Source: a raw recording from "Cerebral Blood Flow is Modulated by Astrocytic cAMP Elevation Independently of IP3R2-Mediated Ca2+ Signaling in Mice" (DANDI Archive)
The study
The authors ask whether a rise in cAMP in mouse cortical astrocytes, which wrap the brain's blood vessels, changes vessel diameter, and whether that needs calcium release through IP3R2. bPAC, a bacterial enzyme that makes cAMP under blue light, was expressed in astrocytes by AAV.

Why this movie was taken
It is one of several two-channel recordings made to follow astrocyte cAMP and calcium around blue-light stimulation of bPAC; it was not chosen for what it shows. Male C57BL/6j mouse, about 11 weeks, somatosensory cortex, two-photon imaging. Both panels show the same field: left, Pink Flamindo (brighter when cAMP rises); right, GCaMP (brighter when calcium rises). Whether the mouse was awake is not stated. Clip: stored frames 1-150 of 200, clock 0 to 149; each clock 'second' is one frame, and the true interval is unknown. Both channels go dark at 36 to 38, probably detector shielding during the blue-light pulse, whose time is not stored. Frames were resized and smoothed (3 px left, 2 px right), with fixed contrast per panel; motion and bleaching are uncorrected. Flickering grain and fine ripples are detector noise. Scale not recorded; no structures are labelled.

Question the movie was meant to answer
Does astrocyte cAMP or calcium fluorescence change after blue light in bPAC mice, and if so, when and where?

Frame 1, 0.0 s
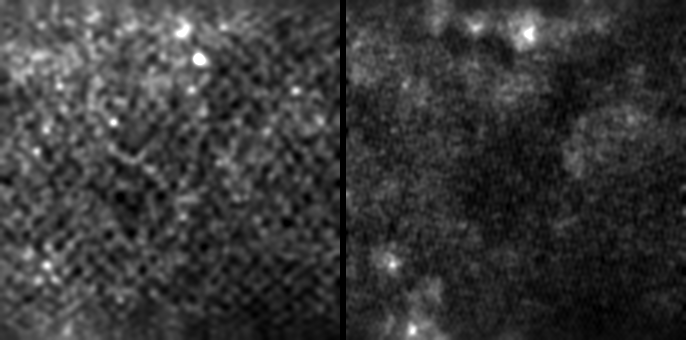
Astrocytes in mouse somatosensory cortex fill the space between neurons with fine branching processes and send endfeet onto blood vessels, so they are well placed to influence vessel diameter. Inside them, cAMP is made by adenylyl cyclases and removed by phosphodiesterases, while calcium can be released from the endoplasmic reticulum through IP3R2. Here the astrocytes carry bPAC, so blue light should make them produce cAMP without any receptor being activated. Pink Flamindo reports whether cAMP rises, and GCaMP whether calcium follows, which would suggest that the two pathways are coupled.

The tissue is now at baseline, before the presumed light pulse. GCaMP shows a low, patchy haze, probably fine processes, with a few brighter spots that could be cell bodies, thick processes or local calcium activity; a single frame cannot separate high calcium from high sensor expression. Pink Flamindo is weak and close to the noise, with scattered bright points and a thin curved line bordering a darker patch. That line may be a process or endfoot along a vessel or around an unlabelled cell body, but nothing here identifies it. The dim areas could be vessels, unlabelled cells or poorly expressing tissue. Resting cAMP cannot be read from this brightness, only later change relative to it.

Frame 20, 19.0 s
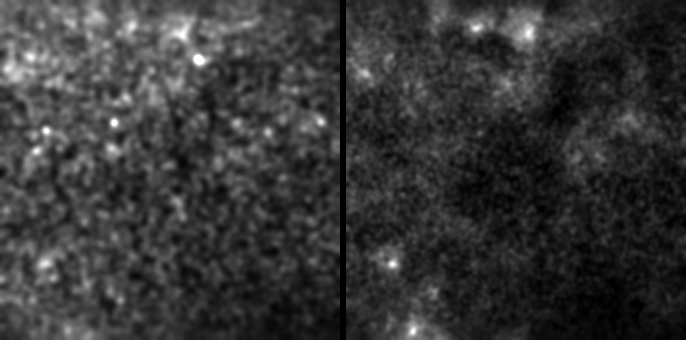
The astrocytes stay at baseline, with no sustained rise in cAMP or calcium. Three structures glow at matching places in both sensors throughout, two near the upper and lower edges and one at lower left, so they are probably cell bodies or thick processes co-expressing both sensors, although shared autofluorescence or bleed-through could also match. Their steady GCaMP signal suggests high expression rather than a lasting calcium event.

One small site near the left edge does signal: its GCaMP rises about 50% over one or two frames at 12 s, then more weakly at 19 s, while the fixed structures hold. This is probably a spontaneous calcium microdomain in a fine process, the kind of activity astrocytes show at rest. Pink Flamindo does not rise with it.

Pink Flamindo background steps up across the whole field at 17 s, by the same amount in the darkest tissue as in the bright structures, so it is a detector offset and not cAMP. The brightest Pink Flamindo point has no GCaMP counterpart and stays bright. It may be sensor trapped in lysosomes, as happens with the mApple-based sensor jRGECO1a (PMC4846379), and would then say little about cAMP. The thin curved line in the first frame does not persist, so calling it a process or endfoot is no longer supported.

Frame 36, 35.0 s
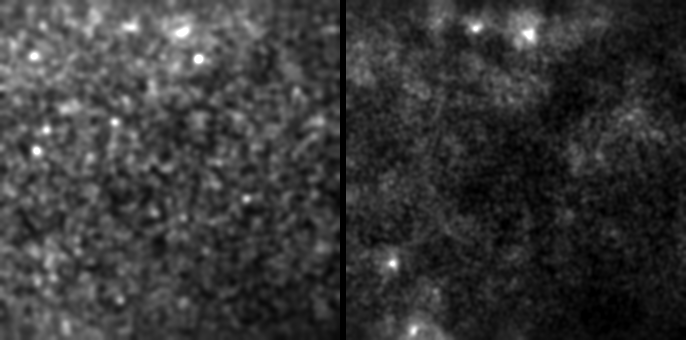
The astrocytes remain at rest up to the last frame before the dark gap, with no sustained rise in cAMP or calcium. The GCaMP-bright structures and surrounding haze keep their places and brightness, the field mean varying by only about 2%, so there is no sign of a calcium wave or a lasting store release. The left-edge site that signalled at 12 and 19 s stays quiet here, as expected if its calcium events are brief and sporadic.

Several small Pink Flamindo points on the left return to the same places, so they are probably real compartments, perhaps sensor aggregates or lysosomes, rather than random grain as I implied. Several weaken around 26 to 27 s and then recover. GCaMP does not dim with them, so photon noise in a very dim channel explains this at least as well as a focus shift, and better than cAMP falling and rising in each. The lower-left Pink Flamindo match also varies and is weak now, so co-expression there is less certain than I said.

Pink Flamindo background has stayed raised since 17 s, so this stretch is a false high baseline unless that offset is allowed for. A believable response to light must exceed this flicker and appear in tissue, not in the dark areas.

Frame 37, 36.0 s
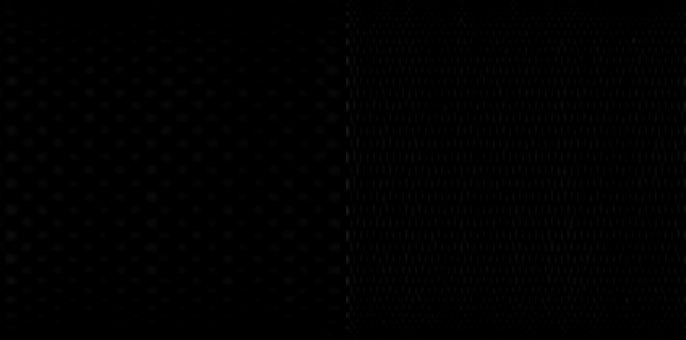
The astrocytes cannot be read at this moment: both sensors vanish together across the whole field within one frame, including the bright points that were stable before, leaving only a regular detector or compression pattern. A loss of cAMP or calcium would not erase every structure at once, so this is the detectors being shielded, probably for the blue-light pulse.

If the pulse is being delivered now, the cells' hidden chemistry is probably just starting. In other work, blue light excites the flavin in bPAC's BLUF domain, which switches on its cyclase to convert ATP to cAMP; activity then decays over seconds to tens of seconds after light off, while phosphodiesterases clear the product. Rising cAMP could act through PKA or Epac, and might or might not reach IP3R2 calcium release. None of this is visible here, and any response that rises and ends inside the gap would be missed.

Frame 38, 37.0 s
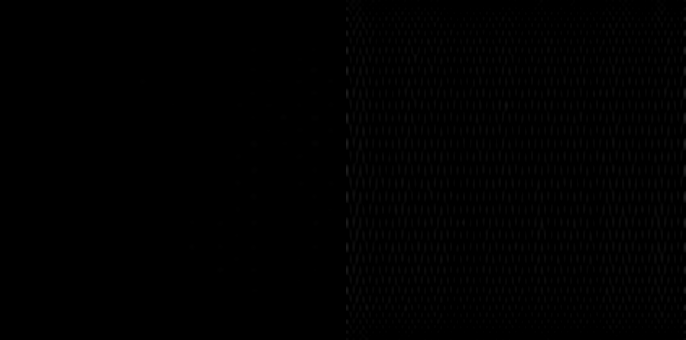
The astrocytes stay hidden, so this interval says nothing about their cAMP or calcium. What remains in the Pink Flamindo channel nearly vanishes while the GCaMP channel keeps its regular grid, slightly stronger; neither contains any cell structure, so the difference is detector background, not cAMP falling or calcium rising.

If blue light is still on, bPAC is probably still making cAMP, and the level in each process would depend on how much enzyme it expresses, how much light reaches it, and how fast its phosphodiesterases break cAMP down.

One caution applies when the signal returns. Pink Flamindo is built on mApple, and other mApple-based sensors are known to brighten briefly after blue light without binding their ligand. A jump present in the first visible frame that then fades could therefore be photoswitching, whereas a gradual rise that lasts in the cells would be better evidence for cAMP.

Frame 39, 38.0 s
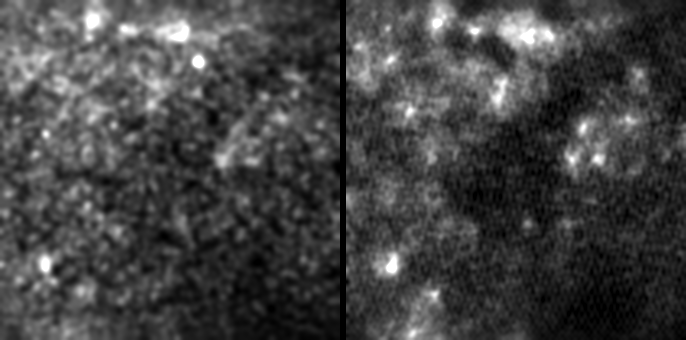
The astrocytes come out of the dark gap with calcium rising across the tissue: mean GCaMP, above its dark level, is about 1.8 times baseline in this first visible frame. It is brighter at the upper edge, through the upper-left tissue, at lower left and in a cluster of spots right of centre, while the darkest tissue barely changes, so this is signal in labelled cells rather than a lift in the whole image. Most sites in the upper and left tissue are well up, but the bottom-edge structure is still at baseline, so the cells or their processes do not start together. bPAC-made cAMP could be driving this: in cultured astrocytes, light-driven Gs-type signalling raised calcium through adenylyl cyclase and phospholipase C, largely by released ATP acting back on the cells (PMC4169180). Arousal by the light is another possibility if the mouse is awake.

Pink Flamindo also brightens at many of the same places, by roughly one-seventh of the GCaMP rise in raw units. That could be cAMP, but such close tracking is also what GCaMP bleed-through would give, and mApple photoswitching remains possible. The whole image sits slightly lower in this frame. A shift in depth could contribute, so the next frames, once the tissue settles, will be the test.

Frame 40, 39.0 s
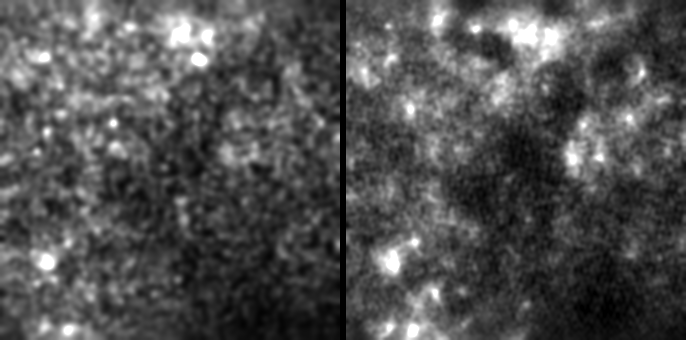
The astrocytes are now at the height of a tissue-wide calcium response: mean GCaMP reaches about 2.4 times baseline, and roughly 70% of the field has at least doubled. The right-hand cluster, the upper-left tissue, the upper edge and the lower-left structure all brighten, and sites that lagged now catch up, including the bottom edge and a small neighbour of the lower-left structure. Upper and left tissue had already gone much of the way one frame ago, whereas the lower and right tissue had managed about a third. The onset is therefore staggered, but nothing shows a front travelling from cell to cell. Near-simultaneous onset suggests a shared trigger, such as bPAC acting in every expressing cell, rather than one cell igniting its neighbours. Release through IP3R2 is a likely source but cannot be seen here.

A focus shift is a poor explanation, because the tissue has returned to its baseline position, the elongated dark patch at the upper edge keeps its outline, and the Pink Flamindo points are still in place.

Pink Flamindo peaks in the same frame and at the same sites, still at about one-seventh of the GCaMP change. Bleed-through could account for most of this, so it is not yet evidence of cAMP.

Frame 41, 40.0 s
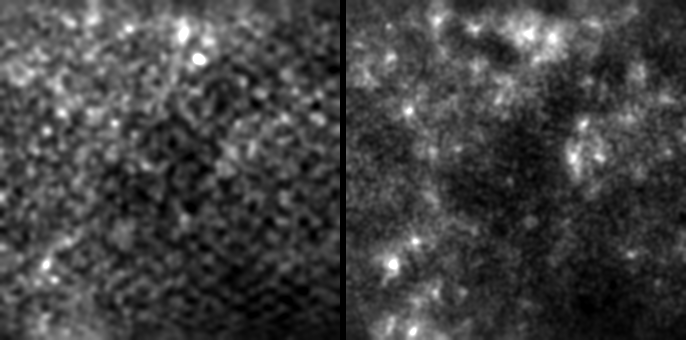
The astrocytes are already clearing the calcium: mean GCaMP drops from about 2.4 to 1.8 times baseline, so the response remains strong but is past its peak. Pumping by SERCA and the plasma membrane, with release shutting off, would produce such a decline. It is uneven. The right-hand cluster, upper-left tissue and the structure just right of the upper-edge pair stay two to four times their resting level, whereas the bottom edge has lost about two-thirds of its rise. The small neighbour of the lower-left structure also decays slowly. Sites differ in onset and decay, which fits separate processes handling their own calcium better than one focus change affecting everything.

Pink Flamindo dims in the same structures, still in proportion to GCaMP. A cAMP rise outlasting the calcium would have broken that proportion at these sites, so most of the fast Pink Flamindo change is probably bleed-through. A small cAMP rise beneath it could still be hidden.

At lower left, a short oblique Pink Flamindo streak points toward the small neighbouring GCaMP spot, so the two may lie along one process, if it persists.

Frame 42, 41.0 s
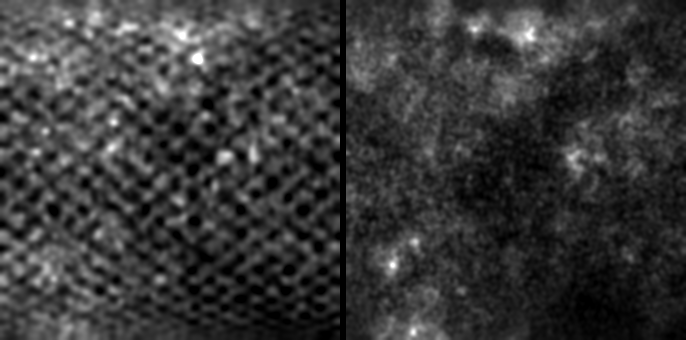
The astrocytes have cleared most of the calcium: mean GCaMP is about 1.2 times baseline, down from 1.8 one frame ago. The upper edge, the lower-left structure and the upper-left tissue are close to rest, including a small site that was bright a frame ago. The right-hand cluster is still about 60% up, mainly in its left part, and the small neighbour of the lower-left structure remains nearly four times its resting level. This order, fast in some places and slow in others, fits calcium being pumped out locally at different rates. The tissue stays in register, so slipping out of focus need not be invoked.

Pink Flamindo is now overlaid by a regular detector ripple, so its fine texture cannot be read as cAMP. The presumed trapped-sensor point and upper-edge haze remain. A compact Pink Flamindo spot coincides with what is left of the right-hand cluster, but within the ripple it is not evidence of cAMP. The lower-left oblique streak is gone, so my suggestion of a process there is unsupported.

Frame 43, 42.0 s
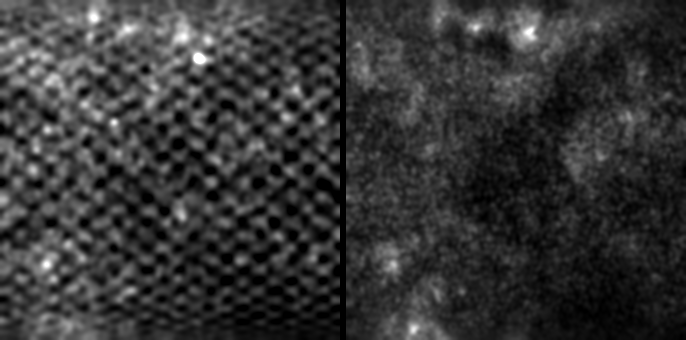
The astrocytes are nearly back at resting calcium: mean GCaMP is about 12% above baseline, so the whole visible response has lasted some five frames. The upper- and bottom-edge structures and the lower-left structure are at rest. The right-hand cluster has lost its discrete spots and is now a haze about a quarter above rest, and the small neighbour of the lower-left structure is the slowest to recover. A brief, self-ending calcium rise like this is what store release followed by SERCA and membrane pumping would give, although entry from outside the cells would look the same.

Pink Flamindo has returned close to its earlier level too. The compact Pink Flamindo spot at the right-hand cluster is gone, so it was probably ripple, noise or bleed-through. The brightening at lower left is one frame within the ripple and does not show cAMP rising there. A cAMP rise of the size the calcium signal might suggest is not visible. Only a change of a few per cent, too small for single frames, could remain. The presumed trapped-sensor point stays bright.

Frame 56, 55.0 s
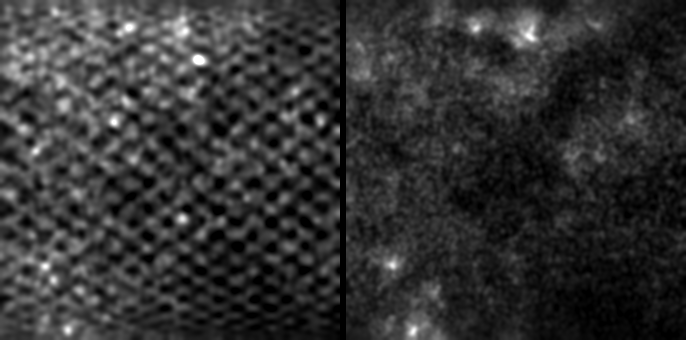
The astrocytes return to resting calcium by 43 s and then signal again on their own. From 49 to 53 s GCaMP rises at discrete sites: first at an upper-left spot, then across the upper-left tissue and the right-hand cluster, and at the upper edge at 51 s, with mean GCaMP about 17% above baseline. Several of these sites also lit up after the gap. The onsets and decays are staggered over several frames while the lower-left and bottom structures hold and the tissue stays in register, so brief calcium release in several processes explains it better than refocusing. No pulse precedes it by fewer than about ten frames, so it may be spontaneous, an arousal response, or a late echo of the first. It is far smaller than the first response, which therefore stands out as probably light-linked.

Pink Flamindo brightens at these GCaMP sites by the same one-seventh seen after the gap. A fixed ratio in both events points to GCaMP bleed-through. Averaged over many frames, however, Pink Flamindo also stays about 5 to 9% above baseline in tissue where GCaMP is quiet. This could be a small, lasting cAMP rise from bPAC or slow mApple photoswitching. The ripple at 55 s makes apparent contrast there unreliable.

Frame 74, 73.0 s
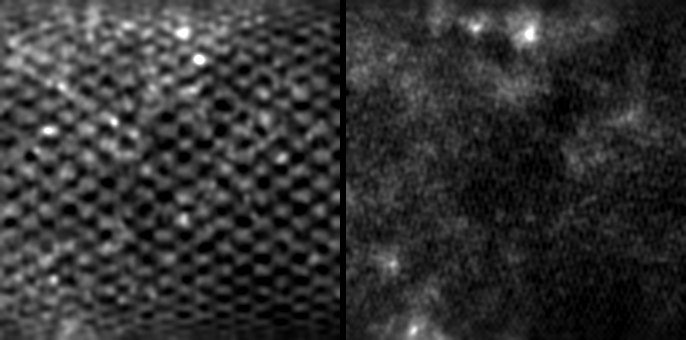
The astrocytes show no further tissue-wide calcium response in this interval. GCaMP structures at the upper and bottom edges hold steady, arguing against a slow, widespread store release following the first one. One upper-left spot, active at 49 to 53 s, brightens again for a single frame at 66 s, probably an isolated calcium microdomain in the same process.

The small Pink Flamindo elevation that outlasted the calcium fades here: averaged through the tissue it is about 2 to 3% above its pre-gap level around 56 to 62 s and level with it in the later 60s. That is the time course expected if bPAC made a little cAMP and phosphodiesterases then removed it; slow recovery from mApple photoswitching would look similar. The ripple at 73 s prevents comparison there. It leaves no calcium signal behind, although cAMP can act through PKA without one.

Among the left-hand Pink Flamindo points, one persists through most frames while neighbours appear and vanish at the same places. Fixed positions support small compartments, but the flicker does not look like separate cAMP pulses and may largely be photon noise.

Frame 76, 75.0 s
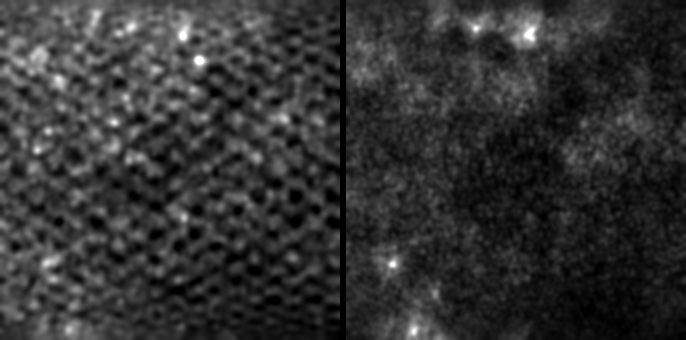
The astrocytes show no new cAMP or calcium response. At lower left, the GCaMP spot looks more compact by 75 s, and Pink Flamindo reappears at the same spot and sharpens at the bottom-edge match. These changes are within frame-to-frame noise and too small to call coupled cAMP and calcium rises, though the shared place again supports co-expression or bleed-through there. The oblique GCaMP streak in the right-hand cluster shrinks to a faint spot and then haze, so it gives little support for a local calcium event. The upper-edge GCaMP structures hold.

Several left-hand Pink Flamindo points stand out at 74 s, then most dim as the ripple weakens at 75 s. Ripple probably boosts some of them, so their flicker in ripple frames says little about the compartments themselves. The presumed trapped-sensor point stays bright throughout.

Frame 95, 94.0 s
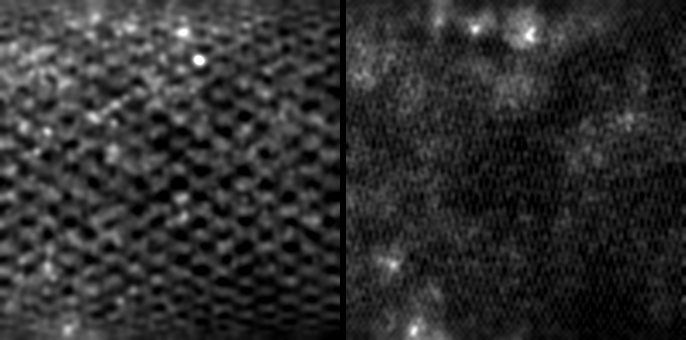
The astrocytes stay at rest, with no new cAMP or calcium response. Pink Flamindo brightens slightly in the upper-edge structures around 81 to 84 s, then slips back while their GCaMP partners stay nearly steady, so this fits earlier flicker better than delayed cAMP accumulation. Averaged through the tissue, Pink Flamindo is now a few per cent below its level before the gap, probably bleaching, so any cAMP bPAC made has been degraded or is below detection. The right-hand GCaMP cluster remains diffuse, and no wave spreads from it.

One left-hand Pink Flamindo point is weaker through about 80 to 87 s, then becomes prominent at 88 and 91 s before dimming again, without a matching GCaMP spot. Its neighbours reappear in the same places in ripple-free frames, which restores some support for real compartments that I had doubted at 75 s. Trapped sensor seen through photon noise and small movements explains this better than a cAMP pulse in one process. The oblique Pink Flamindo streak at 94 s appears as the ripple returns, so it cannot be called a process.

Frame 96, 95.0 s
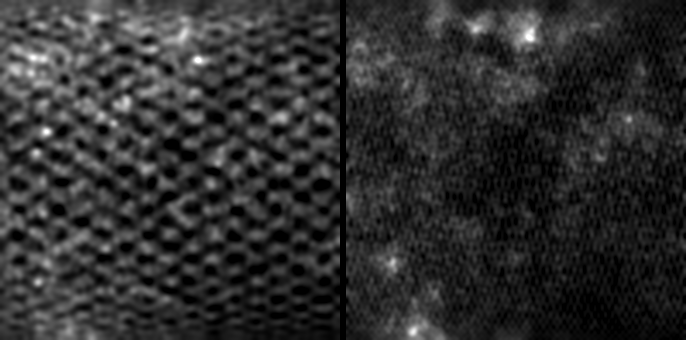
The astrocytes show no cAMP or calcium response in this interval. GCaMP keeps its upper-edge, lower-left and bottom structures at nearly the same brightness, so there is no widespread store release. The right-hand cluster resolves into two small spots within its haze, but these are at noise level, and nothing spreads from them.

Pink Flamindo brightens in a small upper-left group, which could suggest cAMP rising in a few processes. The stronger ripple is a likelier cause, because the pattern rearranges across the whole field within one frame. The oblique streak is lost, so it was probably ripple, as suspected. One left-hand point persists and a neighbour becomes clearer, again compatible with trapped sensor.

The presumed trapped-sensor point dims and the bottom-edge Pink Flamindo match blurs while GCaMP stays sharp. A field-wide focus shift explains that poorly; ripple, or slight movement of a small compartment, fits better than falling cAMP.

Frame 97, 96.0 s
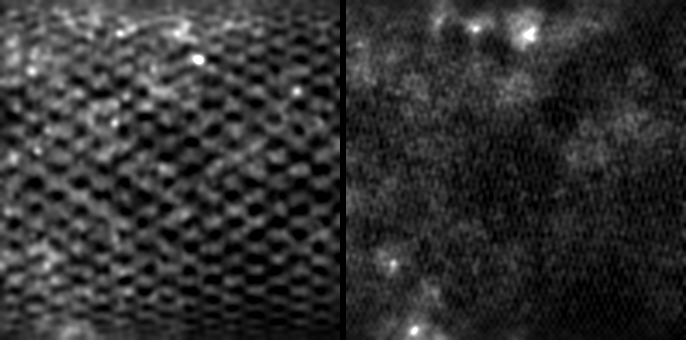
The astrocytes stay at rest, with no new cAMP or calcium response. The small upper-left Pink Flamindo group that brightened at 95 s has mostly dimmed, so it does not behave like cAMP accumulating in a few processes, and ripple remains the better explanation. The presumed trapped-sensor point recovers its full brightness, so its dip was temporary, probably ripple or slight movement rather than a lasting change in the compartment.

GCaMP loses the two small spots in the right-hand cluster and returns to haze, while the upper-edge, lower-left and bottom structures hold. The spots lasted one frame, shorter than the multi-frame events seen at the same cluster after the gap and around 50 s, so noise is likelier than calcium release.

Among the left-hand Pink Flamindo points, the brightest fades while its neighbour stays in place. These probably are compartments, but their frame-to-frame brightness says nothing reliable about cAMP under the ripple. The new Pink Flamindo point on the right has no GCaMP partner and needs to recur before it can be called a structure.

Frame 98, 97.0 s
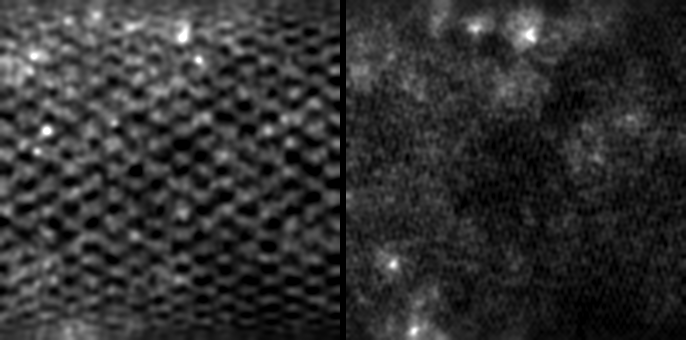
The astrocytes stay at rest, with no new cAMP or calcium response. One left-hand Pink Flamindo point, faint at 96 s, becomes the brightest in its neighbourhood without moving, while the point just beside it stays nearly steady and another to its right dims. GCaMP shows no matching spot. bPAC-made cAMP should diffuse through the cytosol and brighten a stretch of process, so a fixed dot switching this abruptly more likely holds trapped sensor, its brightness altered by small movement, noise or ripple.

At the upper edge, Pink Flamindo sharpens into a compact spot at its GCaMP-bright match, whose GCaMP signal holds. A local cAMP rise without calcium could look like this, but the ripple has rearranged again and the spot would need to persist. The presumed trapped-sensor point dims nearby, again too unevenly for simple defocus.

Small GCaMP spots return in the right-hand cluster without spreading or rising above noise. The right-hand Pink Flamindo point from 96 s is gone, so it was probably noise.

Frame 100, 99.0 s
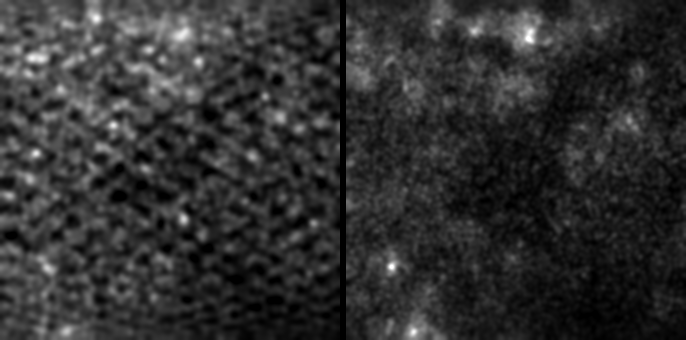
The astrocytes stay at rest, with no new cAMP or calcium response. At the upper edge, the compact Pink Flamindo spot that I kept open at 97 s as a possible local cAMP rise has already loosened at 98 s and is diffuse by 99 s, so it failed the persistence test.

The left-hand Pink Flamindo points again change independently: the brightest weakens and is lost, its neighbour vanishes and returns. The presumed trapped-sensor point flares at 98 s and fades again. Such uncoordinated switching, with no memory from one frame to the next, fits trapped sensor seen through photon noise and changing ripple better than cytosolic cAMP, which should last and spread along a process.

GCaMP spots in the right-hand cluster flicker without spreading. Matching structures in both sensors shift slightly downward at 99 s, so the tissue has moved. This shift is almost as large as the one in the first frame after the gap, yet GCaMP barely changes across the field. Movement of this size in the plane therefore does not brighten the tissue, which strengthens the reading of the 38 to 39 s rise as calcium.

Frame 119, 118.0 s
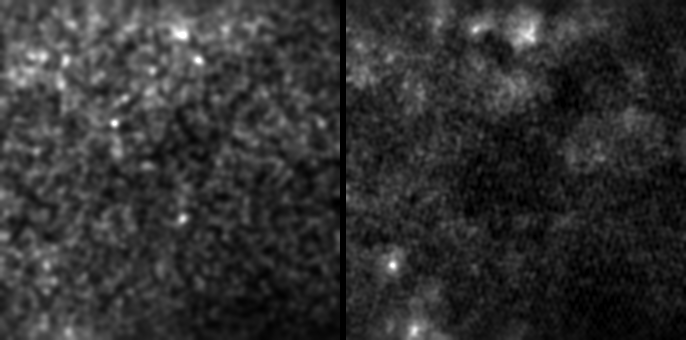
The astrocytes produce another calcium event, small and without any new pulse. From 101 to 104 s GCaMP rises at the left-edge site that signalled at 12 s, at the upper-edge structures and then at the bottom edge, where it peaks one frame later at about 1.5 times rest. The lower-left structure and right-hand cluster stay quiet, and mean GCaMP rises only about 12%. Because some structures brighten while others hold and the tissue stays in register, this is probably spontaneous calcium release in several processes, or a partial response to arousal if the mouse is awake. It also shows that these cells can still signal, so their silence between events is real.

Pink Flamindo brightens with it at the same sites by about one-seventh of the GCaMP change, the ratio seen after the gap and around 50 s. That again points to bleed-through. In quiet tissue Pink Flamindo does not rise, so there is no late cAMP response.

With the ripple gone, several left-hand Pink Flamindo points return to the same places, which supports real compartments, probably trapped sensor, and they lack GCaMP partners. The presumed trapped-sensor point dims briefly by 118 s. The upper-edge GCaMP structures border an elongated dark patch, as they have throughout, perhaps a vessel or an unlabelled cell body.

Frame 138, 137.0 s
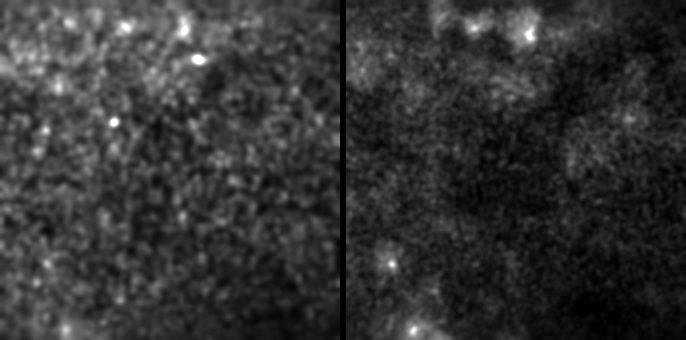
The astrocytes are quiet again, with no late cAMP response and no tissue-wide calcium event. The left-edge site that signalled at 12 s and at 101 to 103 s brightens briefly at 132 s, probably one more spontaneous microdomain, since nothing around it changes. The upper-left Pink Flamindo haze does not climb, and the right-hand GCaMP cluster stays diffuse.

The Pink Flamindo points keep flickering. When the presumed trapped-sensor point dims, at 118 and 128 s, the left-hand pair is lost or faint and a separate point nearer the centre is bright. That hints at compartments exchanging through focus. Over the whole recording so far, however, these points vary almost independently from frame to frame, so the apparent exchange is probably chance. Photon noise on fixed, dim compartments explains it without either a focus cycle or scattered cAMP pulses.

At 134 and 137 s, Pink Flamindo forms a clearer spot at one upper-edge GCaMP match, whose GCaMP signal stays nearly level. cAMP rising without calcium could do this, but so could noise, and it must persist to count. Any cAMP still present is probably below detection.

